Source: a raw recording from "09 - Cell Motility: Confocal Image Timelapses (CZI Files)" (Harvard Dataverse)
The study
Cells carrying a constitutive red reporter were imaged hourly in hydrogels under three conditions, Control, Stiff and CondMed (inferred from names: untreated, stiffened gel, conditioned medium), with three gels and three fields per gel, in four sessions. Species, cell type and gel composition are not stated; 3D culture is inferred.

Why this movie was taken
It is one routine recording in a collection made to track cell motility; this is CondMed, gel 3, field 2, first session. Both panels show the same 639 µm field (10x/0.30, 1.07 µm/pixel). Left, grey: red reporter, maximum projection of 27 planes (nominal step 5.67 µm). Right: the same signal in red over brightfield, middle plane only, which the authors used to track gel drift. 11 frames, 1 h apart, labelled hours 2-12; what hour 0 marks, and treatment timing and dose, are unknown. Drift is uncorrected, so motion shared by the whole field is gel or stage drift. Cells can brighten or fade by changing depth, depth movement is lost in the projection, and the brightest parts saturate. Brightfield also shows objects outside the imaged depth, so lack of red does not mean lack of reporter. Large round outlines are unidentified.

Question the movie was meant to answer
Do the cells move or change shape within the gel over these hours, beyond any shared drift, and if so how?

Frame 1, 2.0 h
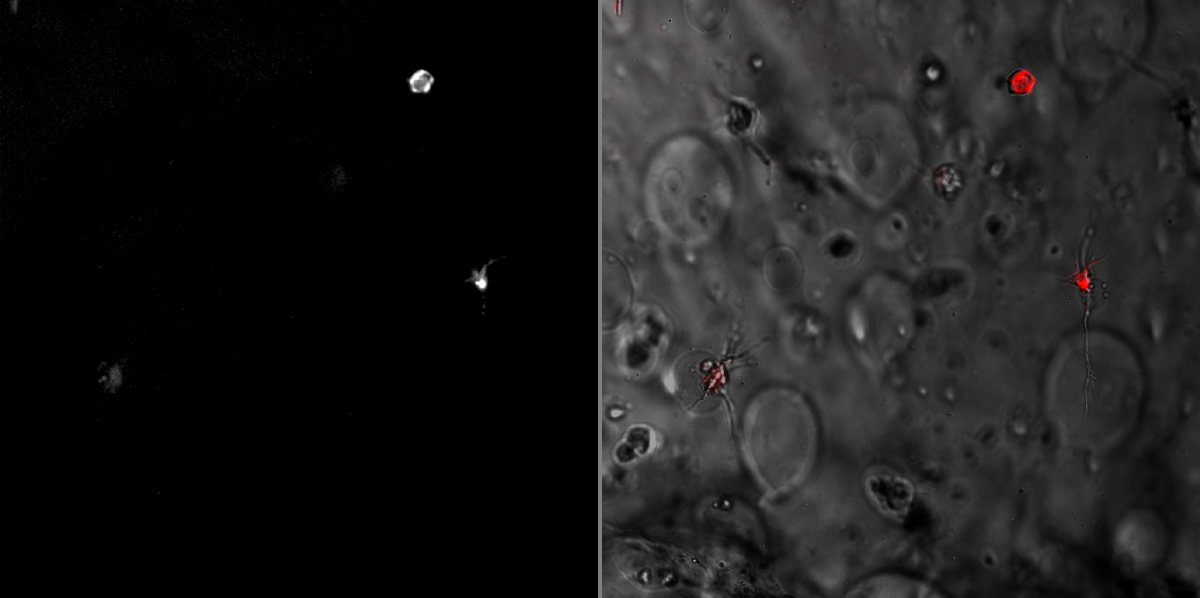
Single cells embedded in a hydrogel can move only by working against the matrix around them. In 3D cultures generally, a cell pushes out actin-driven protrusions, grips the matrix where it offers adhesion sites, and pulls its body forward with actomyosin, squeezing through or degrading the mesh. Conditioned medium presumably carries factors secreted by other cells, which could change how often cells protrude or move; hourly imaging asks whether they do so beyond shared gel drift.

At 2 h the cells are already in different states. The brightest is compact and rounded, about 25 µm across, with at most a tiny nub on one flank, so it has either not spread, has retracted, or is unhealthy. Another has a small body with several short, reporter-filled spikes and, in brightfield, a thin process running roughly 140 µm along one axis with a shorter one opposite. Most of the long process shows little reporter, probably because it holds little cytoplasm. A third, much dimmer cell is also branched, with a cluster of fine processes and one thicker extension, while a faint granular round cell has no clear arms and may be dying. Beyond these, a dark elongated body without visible reporter, in two masses end to end about 70 µm long, lies between the granular cell and a dark cell with a thin kinked process; it is probably a cell out of focus. Some cells have therefore already gripped or penetrated the gel, but one frame cannot show whether these arms are growing, retracting or stable.

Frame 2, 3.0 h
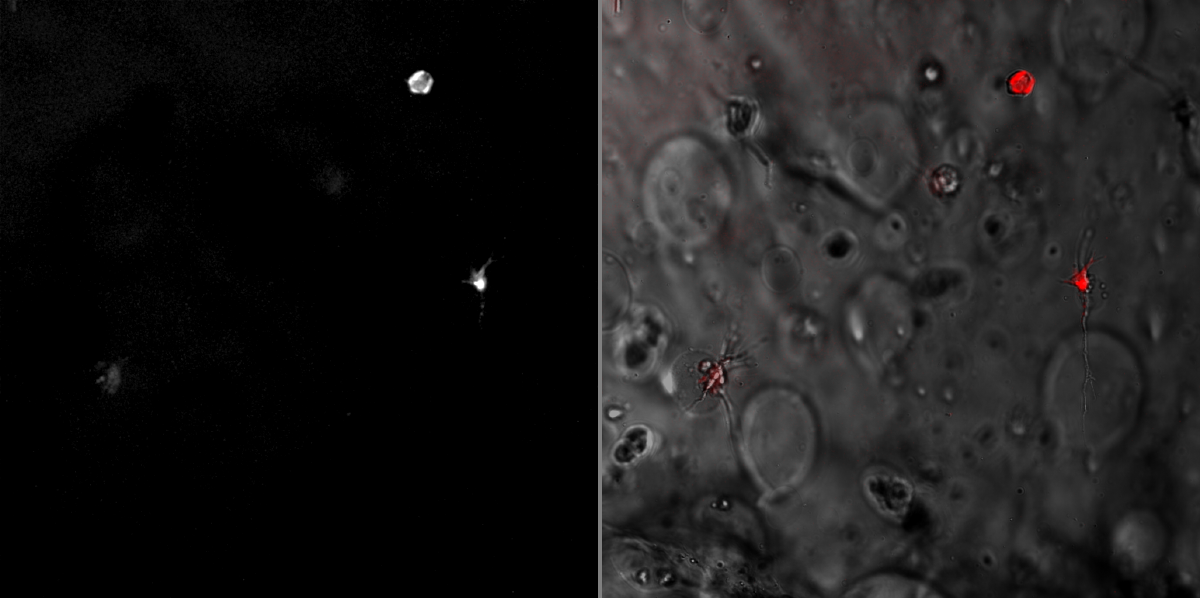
The dark elongated cell reaches forward: its two masses at 2 h now form one continuous dark shaft, and its end nearer the field's centre lies some 15-30 µm farther along its axis, while neighbouring bodies stay put. A cell pushing its contents into a leading extension would look like this, although a tilt into focus could contribute.

The spiky cell remodels its protrusions without moving its body, as if probing the gel rather than pulling itself through it. Its longest reporter-filled arm, which at 2 h curved out beside the shorter process, is now shorter and straighter, with only a faint speck of reporter left near its old tip, so cytoplasm has probably withdrawn from that stretch. A spike on the opposite flank stands out slightly more. Protrusions of this kind usually turn over by actin assembly and retraction, though tilting in depth could also shorten this one. The 140 µm process keeps its course, suggesting a stable hold; the longer line of reporter along it may only be faint signal lifted by rising haze.

The compact cell stays rounded, and the dim branched cell and the dark cell with the kinked process keep their arms and positions. The granular cell remains unbranched. Shared drift is only about 1.5 µm.

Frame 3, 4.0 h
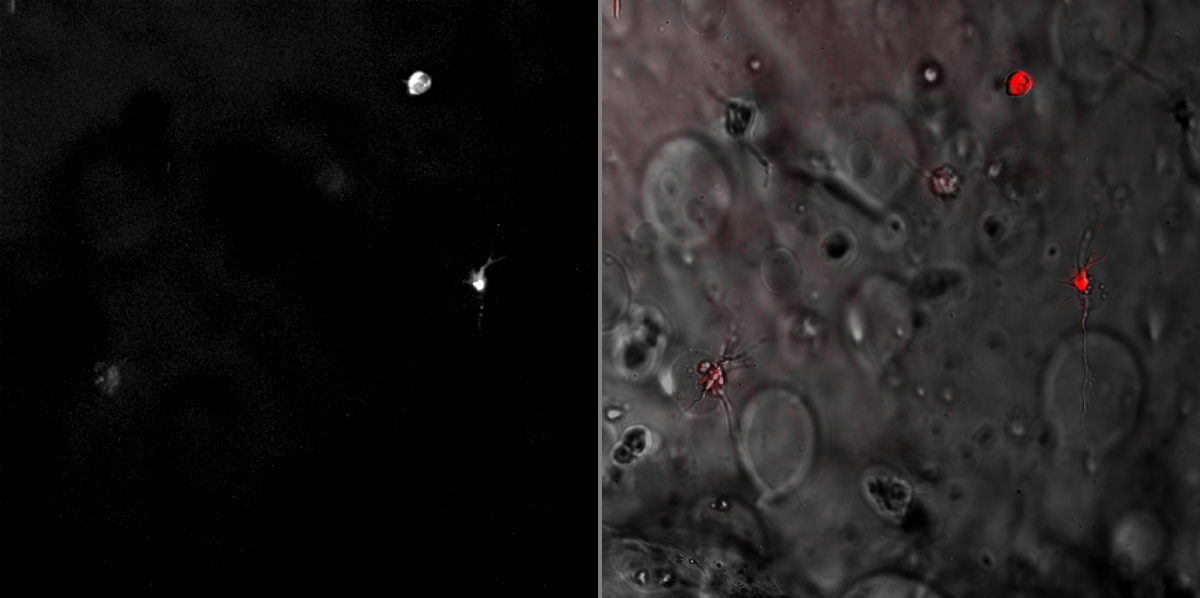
The dark elongated cell carries its bulk forward. Its front lies about another 20-30 µm along its axis, and the mass at its rear has shrunk while the forward mass has grown. In 3D migration generally, the body follows a gripping front, and this transfer fits that sequence, though focus could exaggerate it.

The spiky cell refills or regrows the sideways-curving arm that was shorter at 3 h, so it reaches farther from the body again. With the body and 140 µm process still in place, this reversal fits repeated probing rather than travel.

The granular round cell roughens its edge, which now carries short bumps, including a knob on the side where a faint line meets the cell. Brief extension, probably actin-driven, makes the earlier suggestion that it was dying less likely, although blebbing or a slight focus shift could also roughen the outline. The line itself was already there at 2 h and need not belong to the cell.

The dark cell with the kinked process now shows a thin reporter streak along the outer part of that process, so it may be a labelled cell whose opaque body hides its signal. The compact cell remains rounded apart from a short nub on one flank, and the dim branched cell keeps its arms.

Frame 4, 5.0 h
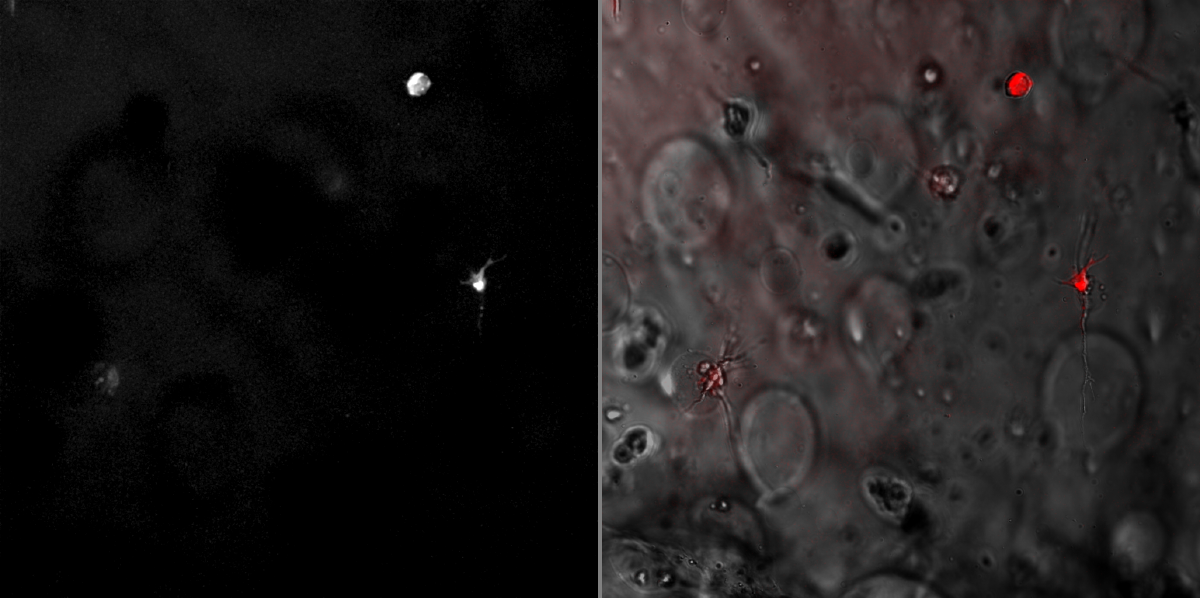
The spiky cell builds along its existing axis. Its shorter process, opposite the 140 µm one, now reaches about 60 µm where it ended near 45 µm at 4 h, and shows two nearly parallel strands where one curved strand was visible. This suggests growth or branching, unless a distal stretch has come into focus: a faint continuation was already hinted at beyond the old end. Its upper reporter-filled arm and flank spike keep their reach, and the body still has not advanced. Reporter looks more continuous along the start of the long process, but haze has risen over the whole field and may simply lift faint signal into view.

The dark elongated cell keeps its front where it was at 4 h while its rear mass fades further, as if it were finishing drawing its contents forward.

The granular round cell is smoother again, without the bumps of 4 h, so these were brief and gained no lasting hold. Blebs, which can withdraw within minutes, would also fit, as would a small focus shift; the faint line meeting the cell is unchanged.

The compact cell stays rounded and the dim branched cell keeps its arms, one of them fainter, while the kinked cell's reporter streak fades but persists in the projection. Shared drift remains slight.

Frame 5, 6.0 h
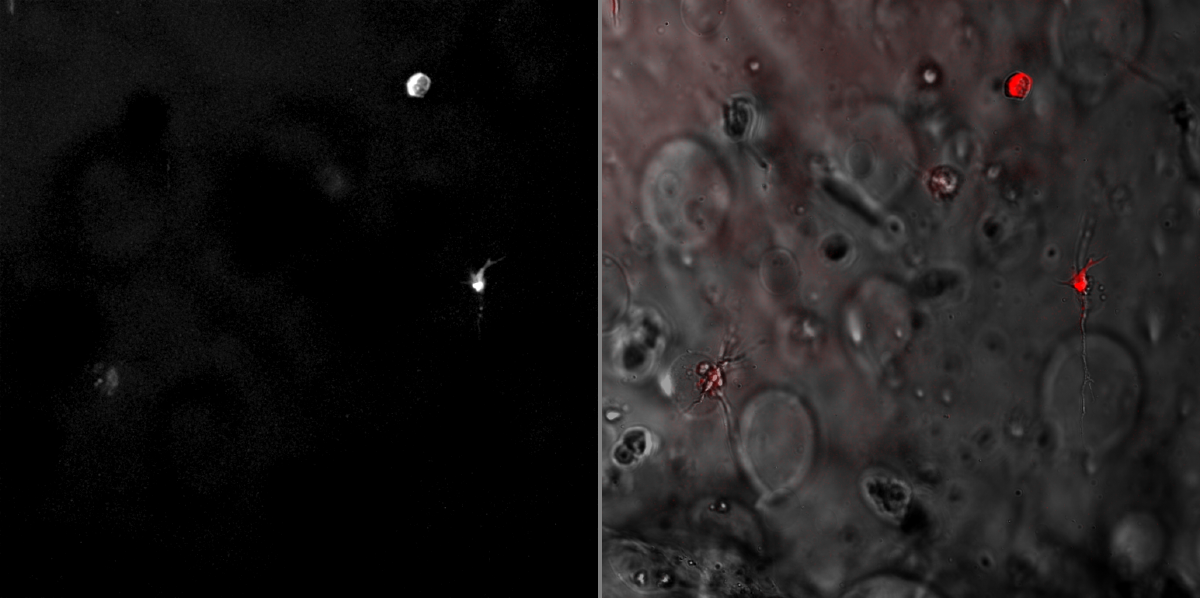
The dark elongated cell has let go of its former position: the rear mass that was still visible at 5 h has gone, leaving a single dark body about 75 µm long farther along the axis. A migrating cell that detaches and draws in its rear would do this, though the rear could also have left focus.

The spiky cell shifts reporter-filled cytoplasm toward its upper arm, which is thicker near the body and keeps its sideways tip, while the spike on the opposite flank shrinks. This probably reflects one arm being favoured as others retract, yet the body has not followed. Its shorter process keeps the reach it gained at 5 h but no longer shows two clear strands, weakening the case for branching. Reporter in the long process is unchanged.

The dim branched cell is losing one arm: a slender process with a rounded end, about 35 µm long and clear until 4 h, is now barely visible, by retraction or by leaving focus. Its other arms hold.

The granular cell stays round, with the same faint line at its edge, so that line does not show renewed protrusion. The compact cell's outline is slightly more angular but has no arms.

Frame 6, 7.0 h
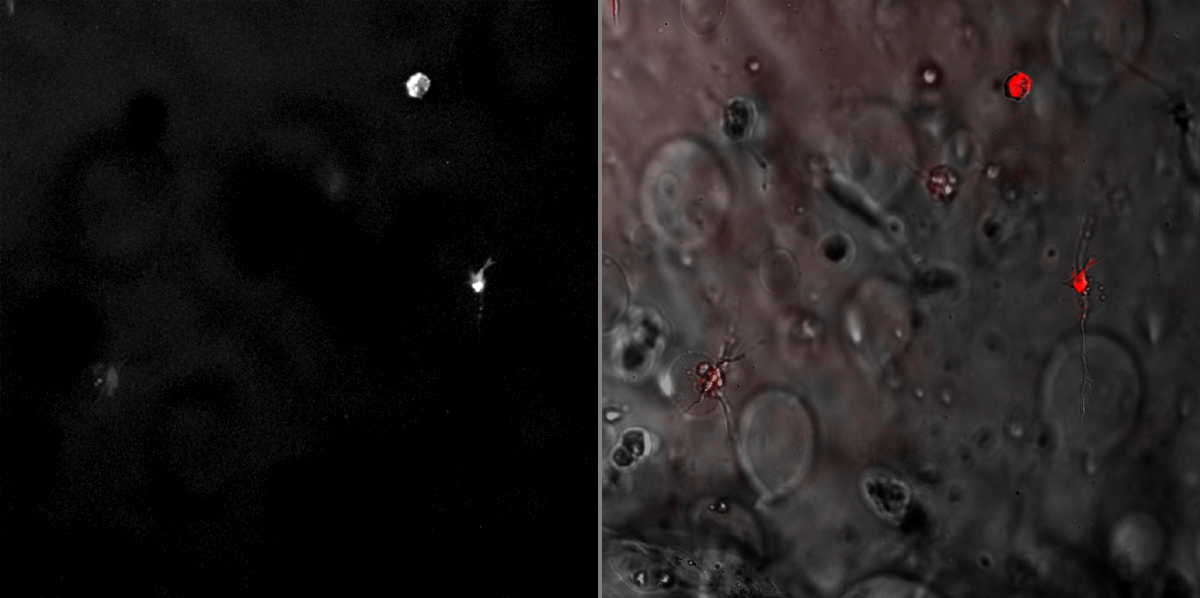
The dark elongated cell extends a thin leading process: a faint dark strip now runs about 60 µm ahead of its body toward a large oval object, and the rear edge of the body has edged forward by a few micrometres. This is the order expected of a cell that probes a path and then pulls its bulk along it, although the strip was faintly begun at 6 h and may partly be coming into focus.

The spiky cell draws in the arm it seemed to favour at 6 h: the thin tip that angled away from the body is gone, leaving a shorter, blunter arm, slightly forked at its end, that still holds reporter. Actomyosin could pull an arm back like this when its tip fails to keep a grip, though tilting in depth could also shorten it. The body and the 140 µm process stay put, so this arm has now shortened, regrown and shortened again without producing travel.

The dim branched cell no longer shows the round-ended arm that was fading at 6 h, while its remaining arms persist. The granular cell stays round. The dark cell's kinked process is fainter near the body but ends at the same place, and its reporter streak is lost in the haze. The compact cell stays rounded with a more faceted surface.

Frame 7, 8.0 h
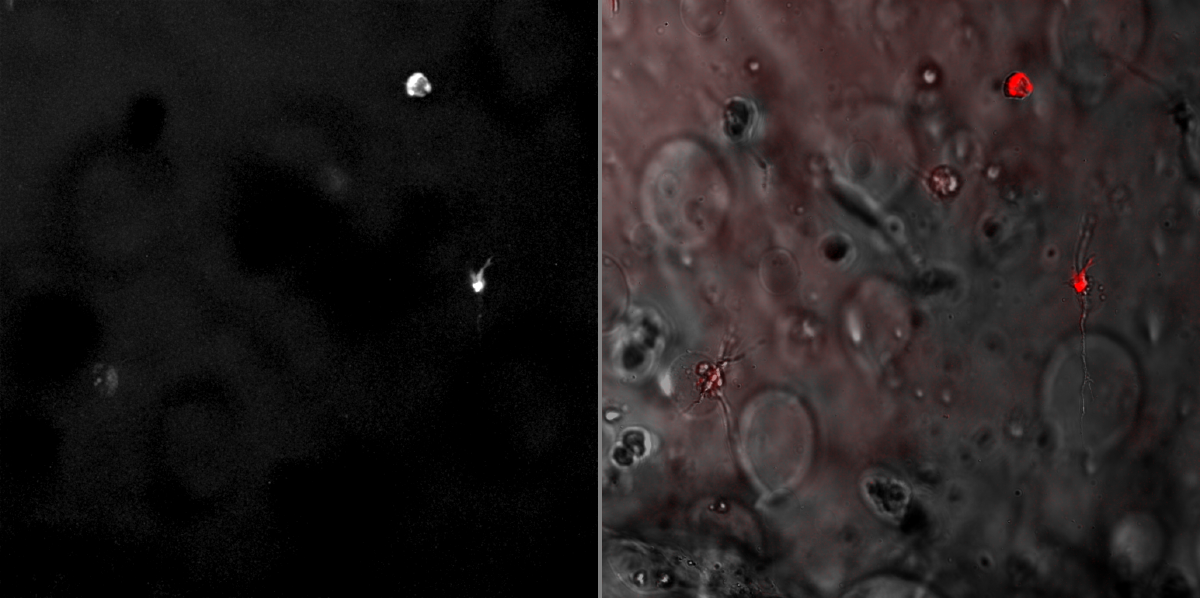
The dark elongated cell keeps moving along the line its leading process marked: that process is more distinct, and the rear edge of the body has advanced by roughly another 6 µm. Slow rear release behind a persistent front fits migration better than a cell merely changing length.

The spiky cell pauses its main arm rather than continuing to withdraw it. The upper reporter-filled arm keeps roughly the length it had at 7 h, while its blunt, forked end has resolved into a single tapered tip. One tip branch may have been absorbed as the other persisted, although a small rotation in depth could also hide the fork. The spike on the opposite flank, already short, is nearly gone. The body and long process hold their places, and one of the two reporter beads near the start of that process is no longer visible, so there is no sign of cytoplasm moving into it ahead of the body, though haze is at its strongest here.

The compact cell changes shape without sending out an arm: a blunt, reporter-filled bulge swells from one flank, beside a darker zone. Blebbing or cortical contraction could do this, and so could a cell in decline. The granular cell is smooth and round, and the dim branched cell keeps its remaining arms in brightfield. Six hours in, most cells reshape locally in place while one appears to travel.

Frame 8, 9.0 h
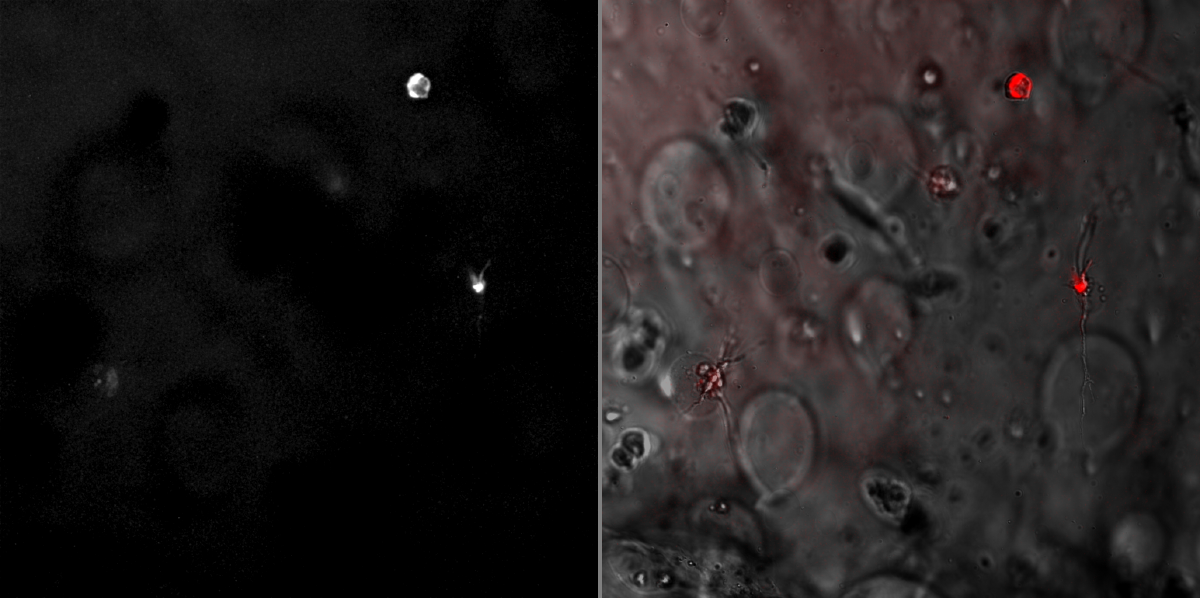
The spiky cell shifts the balance between its arms while staying anchored. Its upper arm keeps nearly the same reach but is thinner along its length, while a broader projection on the opposite flank stands out more, so the two now form a V above the body. Cytoplasm has probably drained from one arm as the other formed or refilled, though rotation in depth could also separate them. At the same time the shorter process, opposite the 140 µm one, darkens and reaches a little farther, to roughly 70-75 µm. Faint reporter persists in the long process, whose course is unchanged, and the body shows no clear advance.

The dark elongated cell creeps on, its rear edge a few micrometres farther and its leading process darker, as if its bulk were following that process.

The compact cell loses the bulge of 8 h and regains a rounder outline. This reversal fits a fluctuating cortex or a withdrawn bleb better than steady collapse, without proving the cell healthy. The dark cell with the kinked process changes shape instead: a ragged lobe stands out from its body while the process keeps its place. The granular cell stays round, with its edge slightly less even, and the dim branched cell holds its remaining arms.

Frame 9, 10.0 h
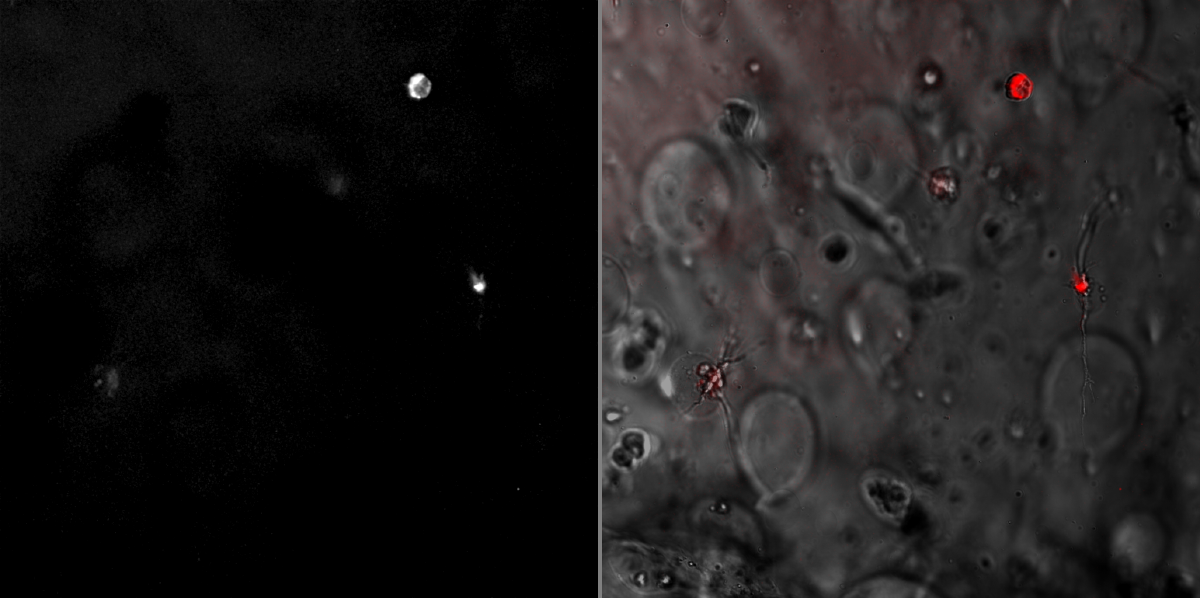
The spiky cell withdraws its main side arm while its shorter process lengthens. Of the V of reporter-filled arms seen at 9 h, the arm that had probed since 2 h has collapsed from about 33 µm to a stub near 14 µm, whereas the broader one on the opposite flank persists. In brightfield the process opposite the 140 µm one now reaches about 100 µm and bends sideways to meet a rounded, out-of-focus object that has lain there since 2 h, perhaps another cell. Retracting an arm may free membrane and cytoplasm for the growing tip, but that link is a guess, and a stretch of process coming into focus could mimic growth. The body and long process have not moved, so extension still does not become travel.

The dark elongated cell does travel: its rear edge is about 9 µm farther than at 9 h, and its bulk is reaching into the path of its leading process.

The compact cell is rounder with a smoother rim, and two darker compartments show inside it. The kinked cell's body stays lobed and looks paler inside, perhaps a shape change or a focus shift, while its process stays put. The granular cell stays round, and the dim branched cell keeps its remaining arms.

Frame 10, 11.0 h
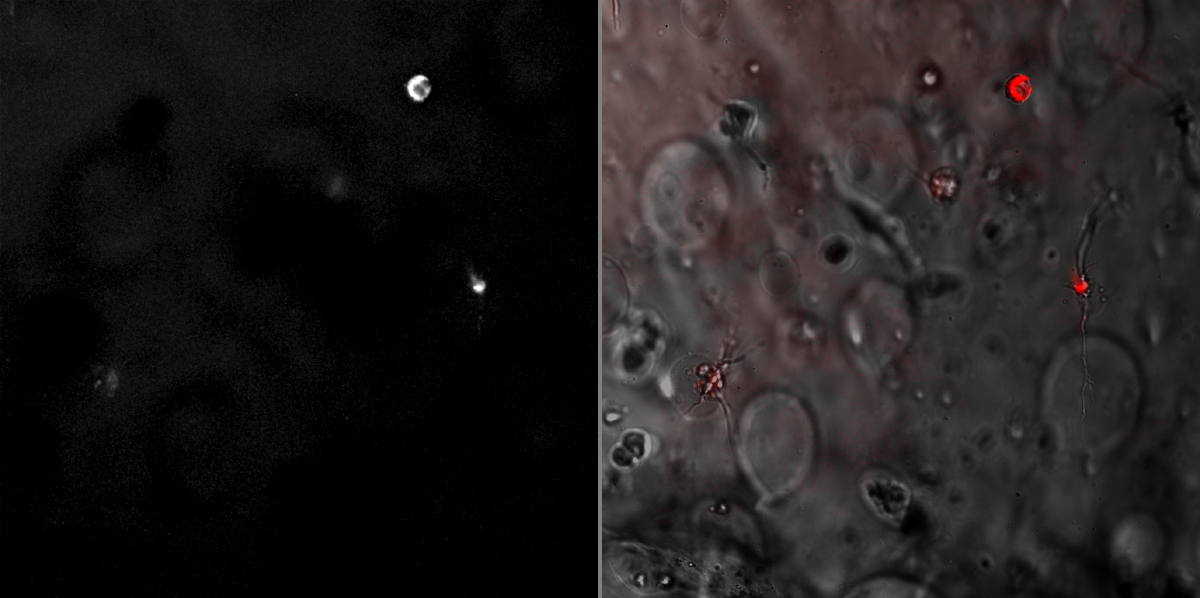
The dark elongated cell now moves faster: its rear edge advances about 15 µm in this hour, and its front and leading process darken as its bulk enters them. Fibroblasts in synthetic gels travel by elongating, attaching, moving the body and then releasing the rear (PMC3857815), and this cell fits that order, although its type is unknown and it is out of focus.

The spiky cell completes an exchange of arms. The stub of its former main arm has all but gone, while the broader, diffuse arm on the opposite flank persists and seems to taper a little farther. The whole field is slightly hazier, however, which lifts faint signal and could account for the added reach. Its shorter process keeps the length and bent end it had at 10 h, so that lengthening has lasted an hour without continuing, and the long process still runs its old course. The body has not followed any of them.

The compact cell stays unspread, but its reporter forms a more distinct bright rim around dark compartments. Vacuoles or other reporter-excluding compartments could cause this, as could deepened surface folds, so its rounder outline at 10 h was not clear recovery. The granular cell stays round, the kinked cell's body remains lobed, and the dim branched cell holds its remaining arms.

